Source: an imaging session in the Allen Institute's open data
# The standard that would not hold still: eye drift, adaptation and omissions in mouse visual cortex

An oddball experiment shows one picture again and again, then asks what the brain does when the picture changes. It assumes that the repeated picture, the standard, is the same event every time. For the visual cortex of this mouse it was not. Each flash of the standard, a drifting grating, tugged the eye about a third of a degree. The tugs added up, the stripes landed on new parts of the retina, and the response passed from one set of neurons to another and back, many times over. The average activity of the population showed almost none of this.

The cortex also held a second surprise. When the standard failed to appear, about one cell in twenty responded strongly to the blank screen, in a way that depended on the preceding repetition. These were rarely cells that preferred the missing grating. They preferred motion across it or, somewhat more often, against it.

## The circuit and the experiment

Primary visual cortex (V1) receives the retinal image through the thalamus. Its neurons respond to edges of a particular orientation in a small region of space, their receptive field. Some also care exactly where the light and dark bars fall within that region, a property called phase sensitivity. The neighbouring lateromedial area (LM) pools the output of V1 and sends signals back. Both areas respond less to repeated stimuli, which is called adaptation. Whether they also predict the next stimulus and signal errors is disputed.

The mouse was a three-month-old male whose neurons, excitatory and inhibitory alike, carried a fast calcium indicator confined largely to the cell body. Two-photon imaging followed 637 active cells in V1 and 560 in LM for 73 minutes. They lay about 70, 190, 300 and 400 µm deep, roughly from layer 1 to the border of layers 4 and 5; only 30 were at the shallowest depth. Activity is given as fractional change in fluorescence (ΔF/F). The mouse was head-fixed, had no task, and ran hard: 84% of the time, at a recorded median of 79 cm/s.

Full-screen gratings appeared for 0.37 s every 0.70 s, and cells began to respond 60–80 ms after each onset. The stripes repeated every 25°, moved at 50° per second and always started from the same place. In the 27-minute **oddball sequence**, the standard, with vertical stripes, appeared 2,134 times. Four deviants replaced it 35 times each: a grating turned 45°, one turned 90°, a motionless one, and an omission. In the **mixed sequence**, shown before and after in the same order, 14 directions, the motionless grating and the omission were equally likely. The directions were 22.5° apart, leaving out two on one side of the standard. A later sequence showed the standard with **irregular timing**.

Unless credited to other work, all numbers come from this one session.

## 1. The repeated grating drags the eye

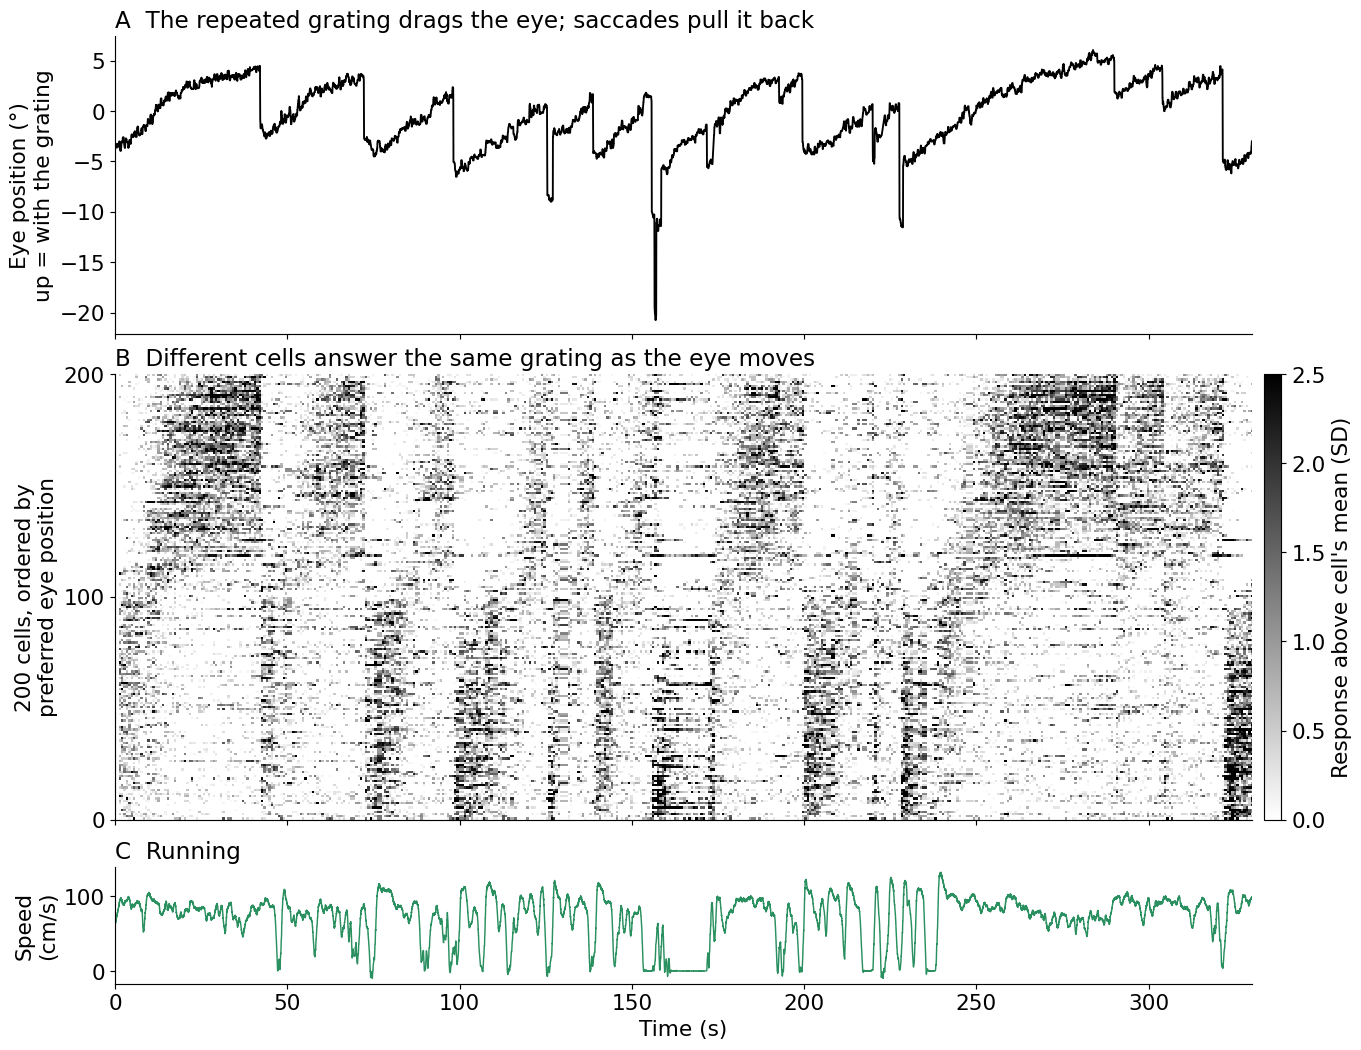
During the oddball sequence the eye traced a slow sawtooth (panel A shows a clear stretch). Each standard moved it about 0.3° in the direction of the stripes, and it slipped back only partly before the next. The net drift was 0.23° per second, against less than 0.06° per second in the mixed sequence, where opposing steps largely cancelled. Saccades, the fast jumps of the eye, came about every 10 s and typically spanned 7°; six in ten went against the drift. Even during running, eye position ranged over 9°, more than a third of a stripe cycle. These angles are approximate, being scaled from how far the cells' receptive fields moved with the eye.

The sawtooth resembles the optokinetic reflex, which steadies the retinal image when the whole scene moves. In the mixed sequence the eye stepped 0.6° with the standard's direction and 0.3° with the opposite one. The steps were tiny, about 2% of the standard's motion in the oddball sequence, and other work shows that the retinal cells driving the reflex prefer much slower movement (Nature Communications 2023, PMC10447436).

Yet the step did not need motion. The motionless grating, which had the standard's vertical stripes, moved the eye the same way and about as far: 0.5° in the mixed sequence and 0.3° in the oddball sequence. A blank screen produced no such step. Simple following of the stripes therefore cannot be the whole cause, and my guess is that the sudden appearance of this particular pattern supplies much of the push. So small a push matters because the sequence repeats it two thousand times.

## 2. The eye decides which cells answer the standard

As the eye crept along, activity travelled through the population, and saccades sent it back (panel B, which shows the 200 most sensitive cells, chosen and ordered using other trials). Eye position affected the response of 61% of all cells beyond what speed, pupil size and elapsed time could explain; chance would give under 1%. Among the 338 cells clearly driven by the standard, the share was 88%. While the mouse ran, eye position predicted 18% of the trial-to-trial variance in responses. Speed predicted 5%, and pupil size none.

Between two eye positions 8° apart, three quarters of the 263 strongly active cells changed their response at least twofold. Half favoured each position, so mean activity hardly moved (0.079 against 0.077). The pattern across cells, however, correlated only 0.35 between the two positions. For comparison, the patterns at the start and end of the oddball sequence correlated 0.92, and the standard and the 45° deviant correlated 0.11. A shift of gaze the size of one saccade changed the cortical picture of the standard far more than half an hour of repetition did, though less than a real rotation.

Repetition seems to sharpen this dependence. For matched eye positions 7° apart, the patterns correlated 0.43 in the oddball sequence, 0.68 under irregular timing and 0.78 in the mixed sequence, though the last figure rests on only 16 trials per position. My guess is that adaptation wears down the cells that respond wherever the stripes fall. Cells that respond at only one position get a rest whenever the eye is elsewhere, and so come to dominate.

## 3. The cells are tracking the stripes

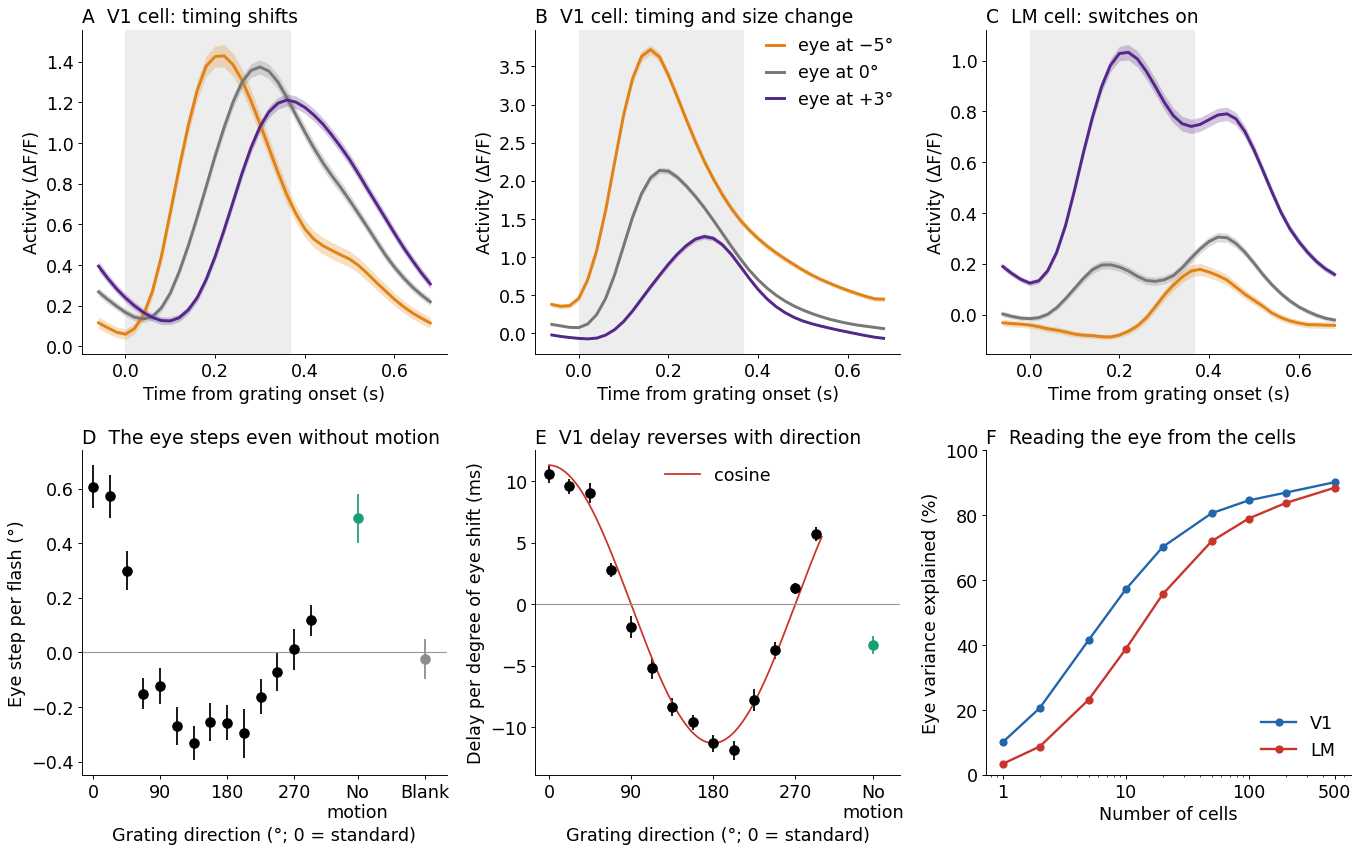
Cells could depend on eye position because they receive a signal about the eye, or simply because the image moves across their receptive fields. Timing separates the two. If the eye has moved one degree along with the grating, each stripe needs 20 ms longer to reach a given receptive field.

Of the 86 V1 cells with a clear peak in mid-flash, 76 peaked later as the eye advanced. Their median delay, across all 86, was 16 ms per degree, close to the geometric prediction. Comparable LM cells shifted by only 5–7 ms per degree. Panels A–C show three strong examples; grey shading marks the grating. Many cells changed in size as well as timing. A likely reason is that one flash carries the stripes through only three quarters of a cycle, so a cell's preferred phase can fall outside it altogether.

The mixed sequence supplies the decisive test. The eye's step varied with the grating's direction but persisted without motion (panel D), whereas the cells' delay followed the motion itself (panel E). The same eye shift delayed V1 responses by 11 ms per degree for the standard, advanced them by 11 ms for the opposite direction, and changed them by only 1–3 ms for horizontal or motionless stripes. The delays followed a cosine of direction with a correlation of 0.99. Neither arousal nor movement of the brain would reverse with the stimulus in this way.

Small groups of cells therefore reveal where the eye points (panel F). Ten random V1 cells explained about 55% of the variance in eye position on held-out trials. LM needed twenty to do the same, as expected if it pools V1 inputs of different phases. The whole population placed the eye with a median error of about half a degree. This readout kept 84% of its sensitivity for the same grating in the mixed sequence, but only about 5% for horizontal stripes. During omissions it kept up to a third, and under 5% once activity left over from the last grating was subtracted. Any non-visual eye signal was therefore weak.

## 4. Deviants are answered by the cells that already prefer them

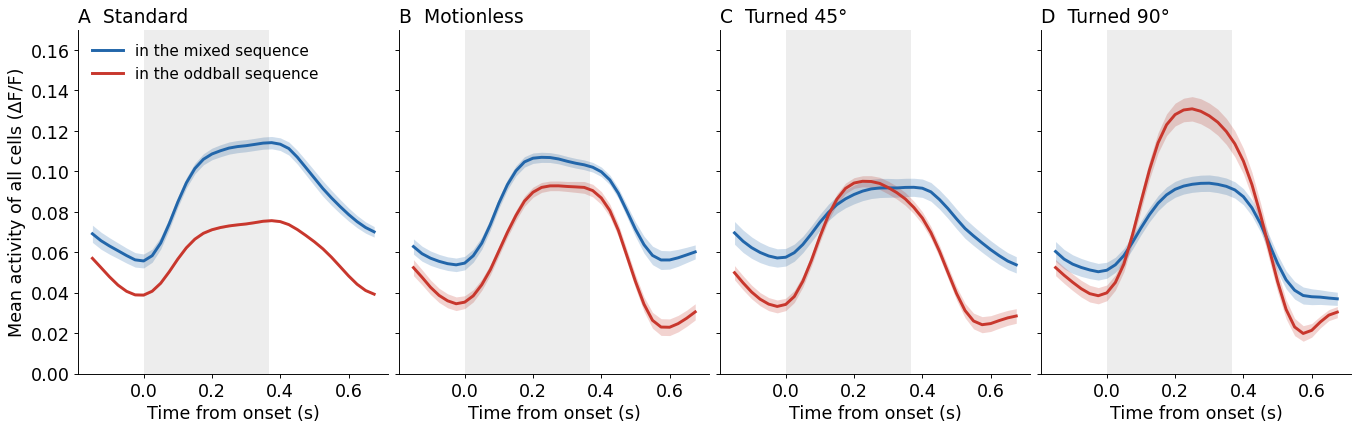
The cortex adapted to the standard with a time constant of about 18 s. Over the whole oddball sequence, activity during the standard was 66% of that for the same grating in the mixed sequence, in both V1 and LM. Some of this adaptation appears tied to the retinal image. When the eye was more than 5° from its recent position, the standard evoked 19% more activity than when the eye had stayed put, or about 12% more after allowing for running and for where the eye pointed.

The deviants formed a ladder. Relative to the same stimulus in the mixed sequence, activity was 84% for the motionless grating, 96% for the 45° turn and 130% for the 90° turn (95% interval 115–148%). The 90° excess survived matching for running and eye position. The oddball sequence also lowered activity between flashes. Measured from that lower floor, the three responses were 102%, 167% and 202%. The order is secure, but whether the 45° turn counts as enhanced depends on the yardstick.

No sizeable group of cells signalled surprise in general; only four were enhanced for all three visible deviants. Instead, the 36% of cells that preferred orientations near the 90° deviant, and already gave about four fifths of the ordinary response to it, supplied 92% of its excess. The pattern across cells stayed nearly the same (correlation 0.92). The probable mechanism is a change of gain: cells tuned to the standard are worn down and recruit less inhibition, while cells tuned across it are rested. An error signal carried by tuned cells would, however, look the same.

Electrical recordings in other mice place the extra response to deviants in the upper layers of V1 (2023 preprint, PMC10153128). The trend here agrees, at 150%, 131% and 118% going down through the three main V1 depths, but those estimates overlap. LM showed no such trend, and no more enhancement than V1.

The mouse may have noticed the 90° turn, though 35 trials give only modest evidence. One to two seconds later it ran about 15 cm/s faster than expected, and its pupil area was 3% larger. These reactions came after the cortical response, and no other deviant reliably produced them.

## 5. An omission activates cells that prefer other directions

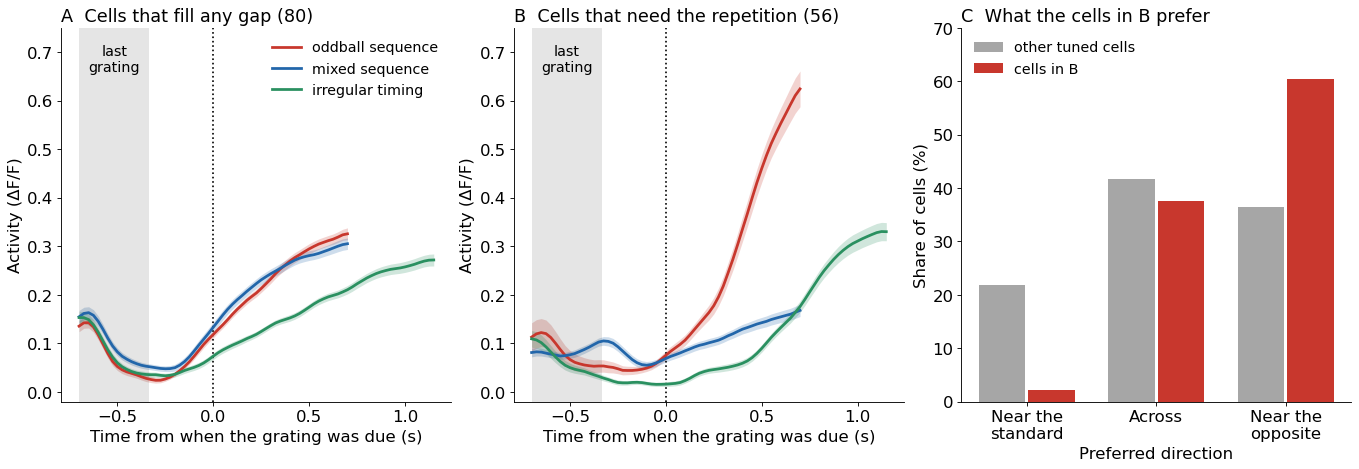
When a standard was left out, 136 cells (11%) became more active than they had been during either the last grating or the usual gap. Only a few would pass that test by chance. They formed a continuum, which can be divided roughly in two.

Eighty cells filled any gap (panel A). Gratings silenced them, and they began to recover before the next was due. They reached the same level during omissions in the oddball and mixed sequences (0.30 and 0.28). Ramps like these, which pass smoothly through the moment of omission, are known from other work (Science Advances 2025, PMC12094227). They need no prediction.

The other 56 cells, 31 in V1 and 25 in LM, needed the repetition (panel B). On trials not used to pick them, they reached 0.47 during omissions in the oddball sequence and only 0.14 in the mixed sequence, although the rhythm was identical. They were slow, reaching half their peak 0.4 s after the grating was due and climbing until the next one arrived. The response was already present at the first omission, 19 s into the sequence. It did not follow running speed, and it was far larger in the cell bodies than in the tissue around them.

If these cells were filling in the expected picture, they should prefer the standard. Of the 48 that were tuned, just one preferred a direction within 45° of it, against 22% of other tuned cells (panel C), though picking cells that outdo their response to the standard favours this outcome. Twenty-nine, or 60%, preferred a direction within 45° of the opposite, against 36% of other cells. That lean was weaker, 50% against 38%, when preferences came from a separate, faster run of gratings. The gap-filling cells had no such bias. Meanwhile, cells that did prefer the standard were at most a quarter as active during omissions in the oddball sequence as in the mixed one.

My guess is a rebound. Repetition tires the cells tuned to the standard and holds their competitors down, and a long enough pause lets the competitors escape. This resembles the motion aftereffect, in which prolonged motion makes a neutral scene seem to move backwards, and which mice show behaviourally (eNeuro 2018, PMC6325549). The resemblance is incomplete: across the whole population, the typical cell preferring perpendicular motion gained as much during omissions as one preferring opposite motion.

One result leaves room for prediction. Under irregular timing, where gaps averaged 0.83 s instead of 0.33 s, the same cells took 0.38 s longer to reach the same level, as if they had adjusted to a longer wait. But they reached only half the height, and the gap-filling cells were delayed about as much, so weaker adaptation to sparser gratings could explain the delay. A larger study of higher visual and parietal areas found no difference between regular and irregular sequences with equal average gaps (Science Advances 2026, PMC13496207). Cells that signal "less of this motion than expected" and cells that rebound from adaptation would look much alike in this experiment.

## 6. Running lifts the upper layers and swaps cells in the deep ones

With eye position held within a common range, 44% of cells were more active during the standard when the mouse ran, and 22% were more active when it stood still. The balance changed with depth. Cells that preferred stillness made up 13% of the population near 190 µm, 22% near 300 µm and 33% near 400 µm.

In V1, running multiplied estimated firing by 3.2, 1.9 and 1.0 at those three depths. The deepest population thus kept its total while changing its active members. The V1 gradient recurred more weakly in the mixed sequence (1.7, 1.5 and 1.1); LM showed no consistent gradient in total firing. The comparison rests on brief pauses, 31 of them for the standard, in a mouse that rarely rested.

When the screen showed only small patches, most of which missed any given receptive field, running changed V1 firing by factors of just 0.9–1.2. That argues against a simple movement artefact. Patches inside the receptive field gave 1.2–1.5 in the upper layers, still less than the full-screen grating. This fits the known finding that running weakens the suppression that large stimuli exert on V1 cells (Current Biology 2013, PMC3661981), which is a plausible mechanism here.

Speed was easy to read from the cortex: 20 random cells explained 62% of its variance, and 50 explained 80%. Pupil area was 17% larger during running than during pauses.

## 7. Preferences outlast half an hour of repetition

Beneath these shifts, the cells kept their tuning. Ninety per cent distinguished among the 14 directions. Of the 904 clearly tuned in the first mixed sequence, 73% preferred the same direction to within 22.5° in the second, 33 minutes later; chance was 20%. Another 12% kept their orientation but switched to the opposite direction. Averaged over the second mixed sequence, the response to the standard's direction was back to 102% of its original size.

Some real change did occur. Tuning curves correlated 0.91 between halves of one sequence and 0.81 between halves of different sequences. Eye position does not explain this, because the loss of similarity remained among trials with gaze matched to within a degree. Slow changes in arousal or focus could contribute, as could plasticity.

A readout trained on the first sequence still worked on the second. From a single flash it picked the right direction out of 14 on 56% of trials with 20 V1 cells, 79% with 50 and 90% with 100. LM gave 45%, 70% and 84%. All cells together gave 98%.

## What this cortex is doing

In this mouse, V1 and, less sharply, LM reported the retinal image down to the position of the stripes, with a gain set by running and by recent stimulation. Nearly a fifth of what looked like noise in their response to a constant stimulus was accurate reporting of an image that the eye had moved. Deviants and omissions mainly shifted the balance among cells with stable preferences, away from those tuned to the standard.

Two experiments would test this account. Starting each grating at a random phase should erase the dependence on eye position, and would show whether the starting pattern is what pushes the eye. Reversing the standard's direction should hand the omission response to a different set of cells, with mirrored preferences.

